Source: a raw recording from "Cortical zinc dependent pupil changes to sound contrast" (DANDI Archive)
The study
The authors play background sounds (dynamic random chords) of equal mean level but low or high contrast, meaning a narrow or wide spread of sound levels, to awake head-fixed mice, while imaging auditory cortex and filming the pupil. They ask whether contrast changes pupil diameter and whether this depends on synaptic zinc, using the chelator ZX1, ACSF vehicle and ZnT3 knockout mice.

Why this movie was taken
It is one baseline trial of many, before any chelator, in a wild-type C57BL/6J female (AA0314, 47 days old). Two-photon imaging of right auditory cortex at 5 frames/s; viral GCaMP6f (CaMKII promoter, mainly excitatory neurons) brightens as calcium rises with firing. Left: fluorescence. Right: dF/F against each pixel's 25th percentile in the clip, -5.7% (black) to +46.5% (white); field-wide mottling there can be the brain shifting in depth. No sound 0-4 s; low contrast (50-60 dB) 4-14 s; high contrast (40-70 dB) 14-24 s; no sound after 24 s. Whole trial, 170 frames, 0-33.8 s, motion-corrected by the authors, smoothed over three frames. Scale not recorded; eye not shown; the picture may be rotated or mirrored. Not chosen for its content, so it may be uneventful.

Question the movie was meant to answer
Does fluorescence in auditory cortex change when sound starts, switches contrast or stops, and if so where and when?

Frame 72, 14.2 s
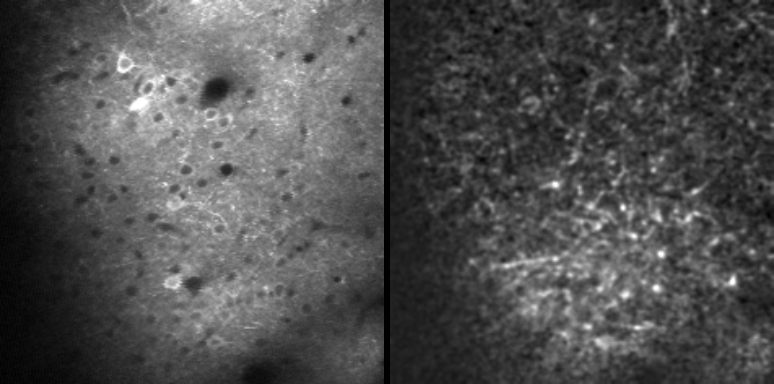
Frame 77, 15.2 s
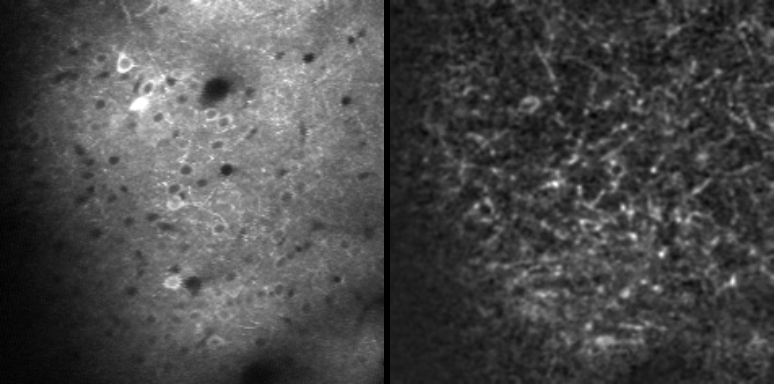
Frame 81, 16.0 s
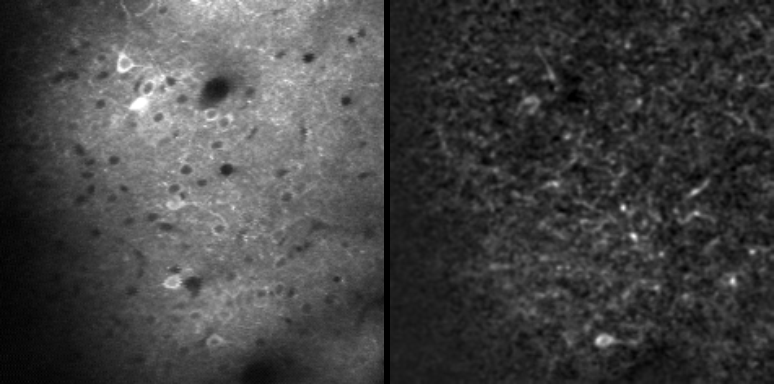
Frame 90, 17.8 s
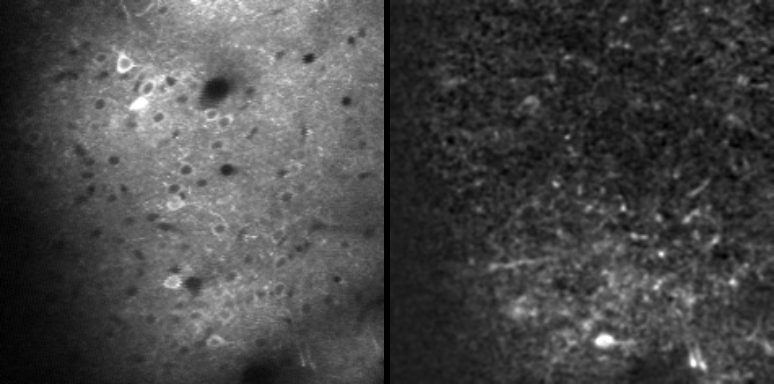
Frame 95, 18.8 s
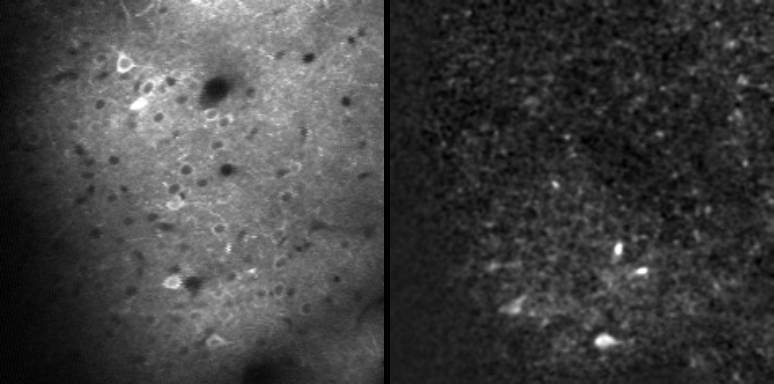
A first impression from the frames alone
One cell body stays raised for the whole high-contrast sound and goes quiet just after it ends. Frames: this cell was faintly visible but not bright in dF/F before the switch. It lights at 14.2 s, stays above the surrounding neuropil through lulls at 16.4 and 20.2 s, and fades by 25.4 s, after sound stopped at 24 s. It did not light this way during low contrast. Knowledge: GCaMP6f decays within about a second after brief firing, so ten seconds needs repeated spikes. Inference: the cell is driven by the louder or wider-ranging chords, or happens to be tuned to them. Most of the population instead shows a brief step.

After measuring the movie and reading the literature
One cell stays active through the wider-ranging sound
In one trial from one mouse, one of about 119 bright spots checked in the hearing cortex, a nerve cell, stayed quiet in silence and during a narrow-range sound, was active in waves for the ten seconds of a wider-ranging sound, and faded within about two seconds after it; whether the sound's range caused this is untested.

What cannot be tested comes first: this is one trial, with no repeat of the cell, no opposite order in this mouse, no chord record and no z-stack. The cause is therefore open.

The observation itself is solid. A ring-shaped soma with a short process stays at baseline through silence and low contrast, rises within about half a second of the switch, stays up throughout high contrast, and falls with a time constant near 1 s from the offset. Every frame from 72 to 120 exceeds every frame to 13.6 s at four neuropil coefficients, and an unselected disc gives the same curve. It is 1 of 119 bright objects in the field to do so; none does so in the low-contrast block or the silent tail. Among 25 possible ten-second windows, only starts near 14-15 s score highly.

The plateau is not flat. It carries bumps near 14.4, 16, 18, 21 and 23.6 s that partly follow local neuropil (r = 0.78). Repeated drive is a reasonable inference.

Processing is unlikely to have produced it. The movie is the whole trial, so excerpting is not an issue. The three-frame smoothing can move an edge by one frame, 0.2 s, but cannot make ten seconds. I measured the fluorescence panel, so the dF/F baseline and scaling do not enter. Shift is at most 0.1 px and 48 neighbouring spots keep nearly the same ratio. Depth shift is unlikely but not excluded.

Whether high contrast caused it is only partly supported. Across six movies, objects raised through one block only number 3 of 706 in high contrast, 1 of 706 in low contrast and 7 of 706 in the easier, shorter silent tail. The pooled count gives no support to a general rule. Targeted candidates point both ways: rec_16124279 has an object confined to a first, high-contrast block, which favours contrast, while all three high-to-low movies also hold second-block, low-contrast ones. Pupil size is largest when the cell is dimmest, so arousal fits poorly.

Such a cell would not surprise. The nearest paper I opened finds incomplete gain control and notes neurons that fire more to some contrasts; contrast-tuned neurons in marmoset and sparse sustained responders in rat are known. What is left is one example in mouse. The source paper and the group's 2022 contrast paper were not readable, so this may already be plotted there. The record itself reports no such cell.

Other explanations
1. Second block or change of background, rather than high contrast (about 0.2). For: second-block plateaus where that block is low contrast, in 3 of 3 high-to-low movies. Against: a clean first-block, high-contrast object in rec_16124279; several of the former are not clear somata.
2. Spontaneous bout matching the block by chance (about 0.17). For: one trial; 7 of 706 objects pass the easier silent-tail test; one best cell was noticed among many. Against: 0 of 119 in this field do so in silence; both edges match the sound.
3. Arousal or movement (about 0.08). Pupil is largest (121%) when the cell is lowest; r = -0.29 over the trial, +0.25 over five high-contrast bins. Movement was not recorded here.
4. Depth shift (about 0.03). Against: neighbours unchanged, shift at most 0.1 px, calcium-like decay. For: shape correlation falls from 0.99 to 0.77, which brighter cytoplasm also gives. No z-stack.
5. Neuropil contamination (under 0.03). For: r = 0.78. Against: the plateau survives every coefficient.

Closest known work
Nearest opened: PMC3133688 (contrast gain control in ferret auditory cortex; passages). It reports incomplete compensation (about 2-fold gain for 3-fold contrast) and cites neurons that fire more to some contrasts. Same: dynamic-chord contrast. Left as new: only one mouse cell's 10 s calcium plateau in one trial, an example and not a principle.
- PMC4977316 (passages) recounts Barbour & Wang 2003: contrast-tuned neurons in awake marmoset cortex. Differs: static spectral contrast, mostly intermediate preferences.
- PMC2214813 (passages): sparse, heterogeneous, sometimes vigorously sustained responses in unanesthetized rat cortex. Differs: 100 ms tones.
- PMC6230796 (passages) and PMC10412650 (passages): contrast gain control in mouse cortex. They measure gain and target detection, in the passages I read.
- PMC7459331 (passage): about 5% of layer 2/3 cells give prolonged bursts to a trained chord. Sparse and prolonged, but learned.
- PMC9295830 (Cody & Tzounopoulos 2022, contrast gain control in mouse auditory cortex; cited): not in the open collection, unread, and the paper most likely to show such traces.

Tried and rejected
- Corrected in this version: my first draft said no comparable plateau was confined to the first, high-contrast block of the high-to-low movies. That was wrong. A check already scored rec_16124279 at 0.118 there (against 0.110 in its second block), and a check shows the object at x275,y186 is clean.
- Frozen-chord idea: this cell and the one in rec_16124267 correlate at zero lag (0.54, rank 3 of 46 shifts; decay-corrected 0.52, rank 1 of 46), but the cells were chosen post hoc and the field-wide template search did not favour the aligned window (rank 31 of 125). Not claimed.
- Plateaus commoner in high contrast or in sound than in silence: not supported (3 v 1 v 7 of 706).
- Pupil-linked drive as main cause, motion and saturation, depth shift: rejected as unlikely.

